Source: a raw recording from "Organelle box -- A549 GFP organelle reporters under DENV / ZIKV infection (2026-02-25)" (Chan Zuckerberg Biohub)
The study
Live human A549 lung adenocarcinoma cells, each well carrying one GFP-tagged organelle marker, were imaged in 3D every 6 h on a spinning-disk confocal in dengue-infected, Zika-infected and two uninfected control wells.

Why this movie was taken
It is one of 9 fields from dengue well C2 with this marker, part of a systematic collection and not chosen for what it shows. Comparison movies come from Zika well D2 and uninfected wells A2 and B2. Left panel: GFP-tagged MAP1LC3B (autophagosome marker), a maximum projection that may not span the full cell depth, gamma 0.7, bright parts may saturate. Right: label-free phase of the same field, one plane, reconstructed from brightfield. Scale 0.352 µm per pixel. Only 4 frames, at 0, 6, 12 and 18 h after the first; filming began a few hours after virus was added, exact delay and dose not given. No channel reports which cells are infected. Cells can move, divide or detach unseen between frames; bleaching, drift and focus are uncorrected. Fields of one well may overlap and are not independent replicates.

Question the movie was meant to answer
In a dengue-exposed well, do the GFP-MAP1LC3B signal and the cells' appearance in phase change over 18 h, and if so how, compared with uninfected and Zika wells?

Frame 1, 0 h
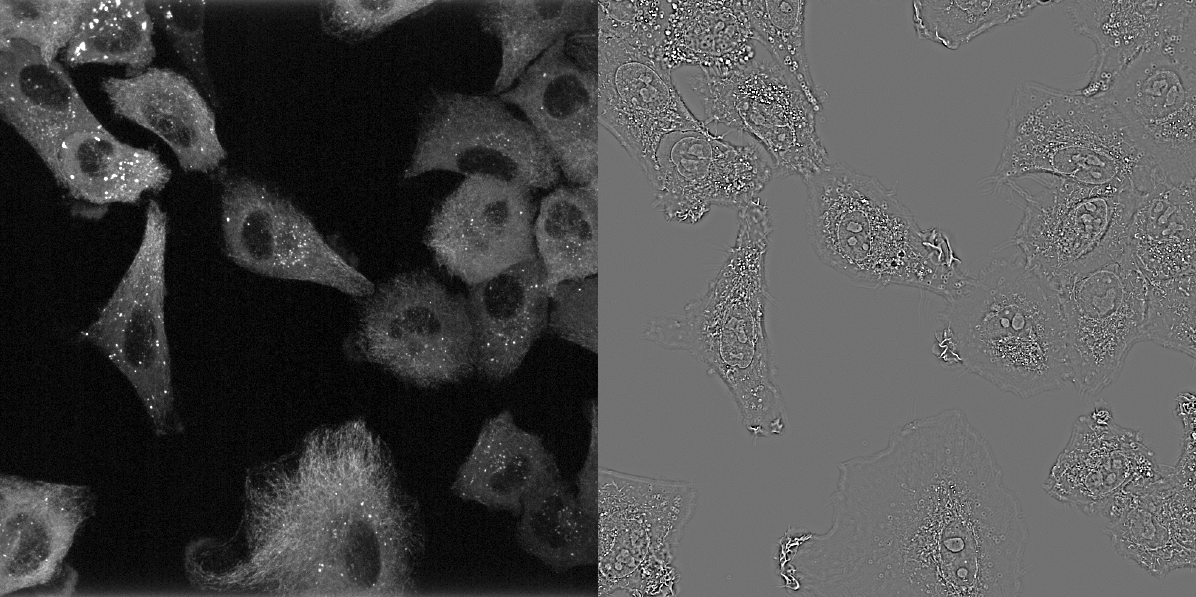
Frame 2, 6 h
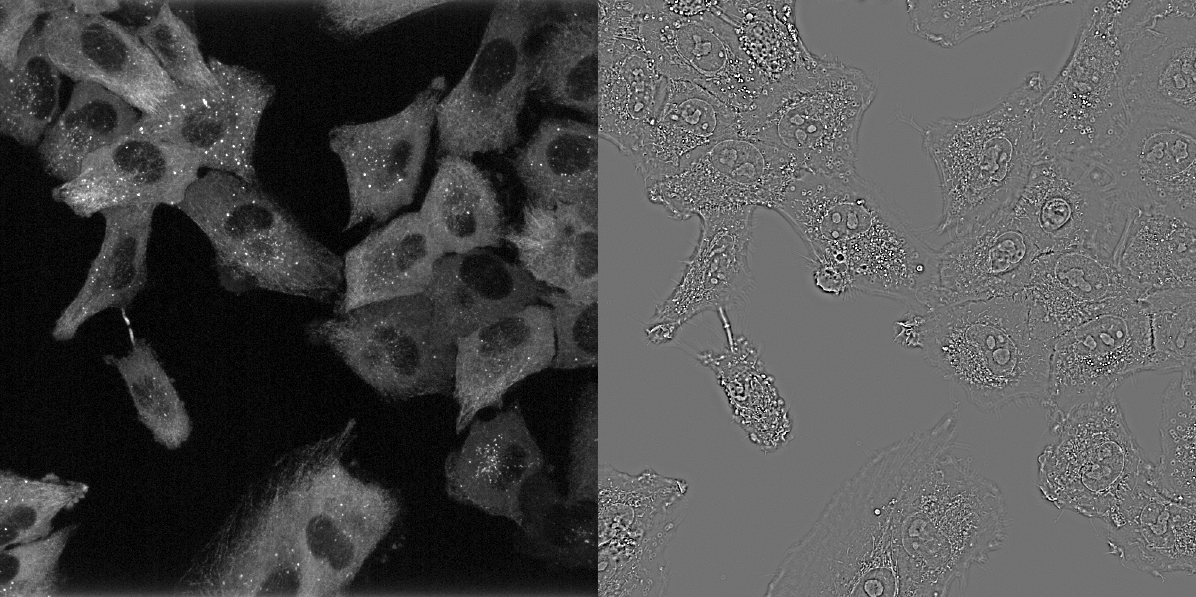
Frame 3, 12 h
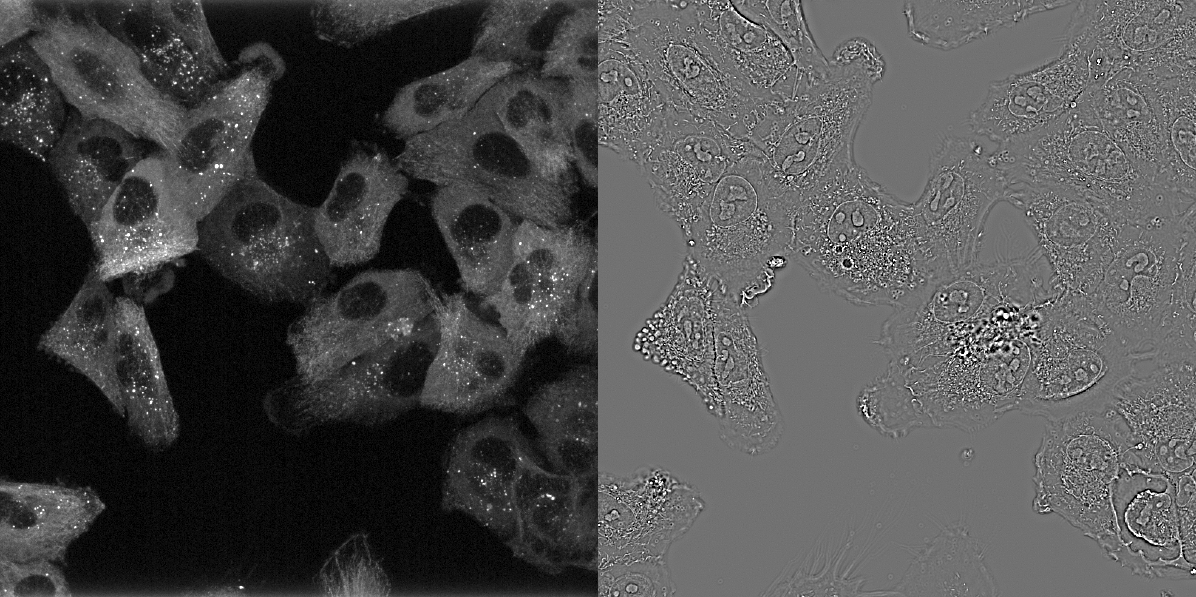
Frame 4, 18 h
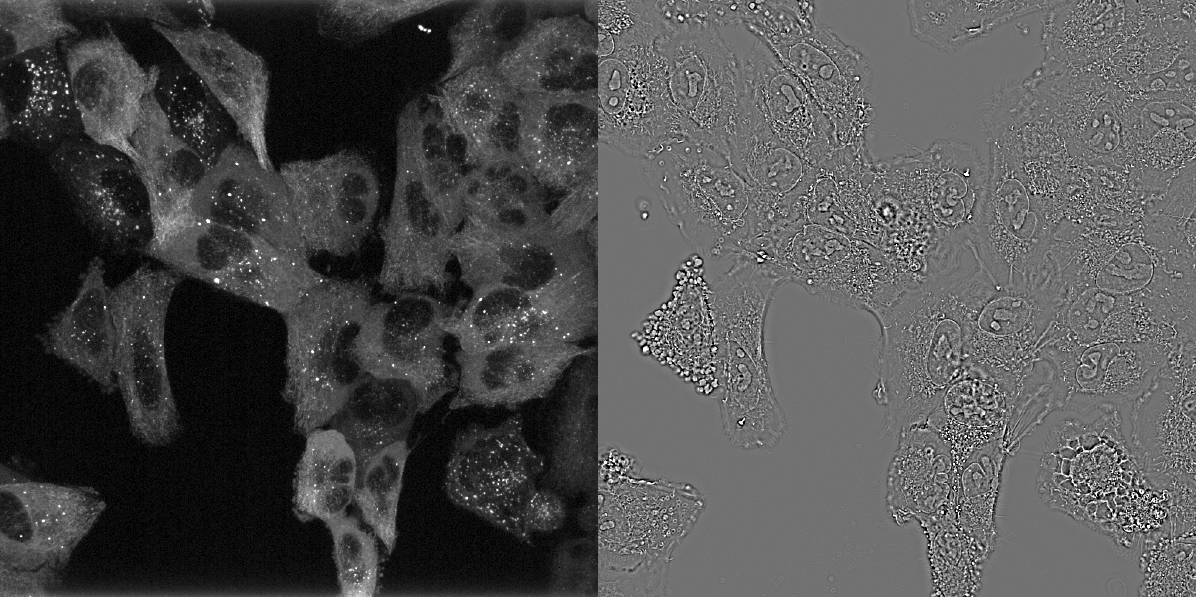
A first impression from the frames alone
Possible cell-in-cell structure, perhaps later resolved into many vacuoles. Seen: at 12 h a clear, reporter-free space curves around a rounded cell body with its own nucleus and a few bright LC3 bodies; at 18 h the single space is gone, a cell here has many smaller compartments, and a small rounded body with puncta lies beside it. Known: in entosis an epithelial cell is enclosed in a large vacuole of its neighbour, LC3 can be transiently conjugated to that vacuole as the inner cell dies, and entotic vacuoles can then shrink by fission into the host's endolysosomal network. Inference: the honeycomb could be the fragmented vacuole of an engulfed neighbour, which would explain both phenotypes without direct viral vacuolation. Retraction of a cell from its neighbours would look similar at 12 h. No LC3 rim is visible, but it could have come and gone within six hours.

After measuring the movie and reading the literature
Clear crescent and vacuolated neighbour: probably not engulfment
In one pair of neighbouring lung cells in a dengue-exposed well, a large clear crescent appears around one cell's nucleus and six hours later the other cell is full of small vacuoles; position suggests two cells changing separately rather than one swallowing the other, but no depth data or membrane label could settle it.

What could not be tested comes first: the closure of the clear space in depth, whose membrane bounds it, infection of either cell, and the identity of the vacuoles. This is one pair of cells in one movie.

The first reader saw a nucleated body in a curved clear space at 12 h and, at 18 h, a honeycombed cell with a granular body beside it, and proposed entosis followed by break-up of the entotic vacuole. Both pictures are real. The link between them is not supported.

The crescent belongs to cell B, which lay flat at the same place at 0 and 6 h with a similar elongated nucleolus. One nucleus is visible inside its outline; the displaced, crescent-shaped host nucleus described for entosis is not. At 18 h the rounded body sits at B's place, while 88% of the honeycomb outline (4,138 of 4,709 px) falls outside B's earlier outline and surrounds the nucleus of neighbour A. The honeycomb therefore most likely arose in another cell, one of the reader's own refuting conditions. The remaining 12% may be A spreading as B rounded up (inference).

Other movies give the likelier reading. At 18 h, 7 cells in one dengue field are honeycombed around their own nuclei; those zoomed at 12 h looked ordinary. At least 4 cells in a Zika field carry large clear vacuoles, one with curved vacuoles close to this crescent. Another dengue field has no clear case. Two uninfected fields have no honeycombed cell, but one control cell has a single large round vacuole. I read A and B as vacuolating separately (about 75%); a cleft left by B contracting is the main rival (about 15%).

Evidence against or weakening this: GFP over the crescent (11-15, against 2-5 in open medium) looked like a covered vacuole, but narrow gaps elsewhere read 15 and 19, so the test failed. GFP in B's window rises from 8.3 to 23.0 between 6 and 12 h; a thicker cell or a new arrival could explain it. One Zika cell may hold a round body within it. Drift checks were noisy; the best is a debris spot in a same-well field that stays within about 2 px.

The crescent is seen in single-plane phase, so projection did not create it, but projection mixes depths in GFP.

Zika-linked vacuolation is known, dengue exposure vacuolates monocytes, and A549 cells vacuolate under a drug. What remains is a live example in dengue-exposed A549 cells. With one well per virus and no infection marker, viral cause is inference. The result is chiefly a correction.

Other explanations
1. B contracts within its neighbours' outlines, leaving a fluid-filled cleft (about 15%). For: B is rounded at 18 h, the crescent abuts cell borders, narrow gaps can read 15-19. Against: continuous scalloped wall; the Zika single-cell match. Not excluded without z.
2. Entosis or another cell-in-cell event (about 7%). For: rounded body in a clear space; GFP rise in B's window; a Zika cell at 18 h near (510,190) holds a round body that might be cell-in-cell or stacking, so such forms may occur in this experiment. Against: no second, crescent-shaped nucleus inside the outline; B was already flat there at 6 h; the honeycomb is mainly A's. Absence of an LC3 rim is weak evidence because it is transient.
3. Artefact (about 3%). The crescent is seen in single-plane phase, so the GFP maximum projection did not create it; it is also dimmer in GFP. Reconstruction ringing sharpens walls but would not make a one-cell crescent. Projection does mix depths, so GFP over the space cannot be assigned to a layer.
Vacuole origin (ER, macropinosome, endosome) cannot be told apart.

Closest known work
Nearest opened: PMC6971992 (review), which cites Monel et al. 2017 for extensive ER-derived vacuoles and paraptosis-like death in Zika-infected cells. Same: large clear vacuoles in flavivirus-exposed cells. Differs: Zika, ER origin shown there and not here. What is left as new is only a live example of the look in dengue-exposed A549 cells with GFP-LC3; infection unproven.
PMC5470047 (Monel et al.): attempted, not in the open collection, not read.
PMC7508361 (opened): Zika-infected human myoblasts, paraptosis-like vacuolation. Different cell and virus.
PMC8121593 (opened): dengue exposure vacuolates blood monocytes, tied to TNF-alpha. Same virus, different cell.
PMC9267113 (opened): drug-induced methuosis in A549, macropinosome vacuoles; no GFP-LC3 colocalisation in MCF7. No virus.
PMC10907354 (opened): entosis review; crescent host nucleus, large vacuole, transient GFP-LC3. Host nucleus not seen here.
The search for flavivirus with entosis gave no infection paper among its hits; this is not proof of absence.

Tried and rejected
Automatic masking of the crescent by low phase texture caught only fragments; hand polygons used. Phase registration failed and GFP registration may be locked to an edge pattern; patch matching was noisy for GFP and empty for phase. GFP level as a test of open versus closed space failed its narrow-gap controls. GFP thresholding at 18 h merged A and the rounded body. Counts are by eye, unblinded, and not divided by total cells.

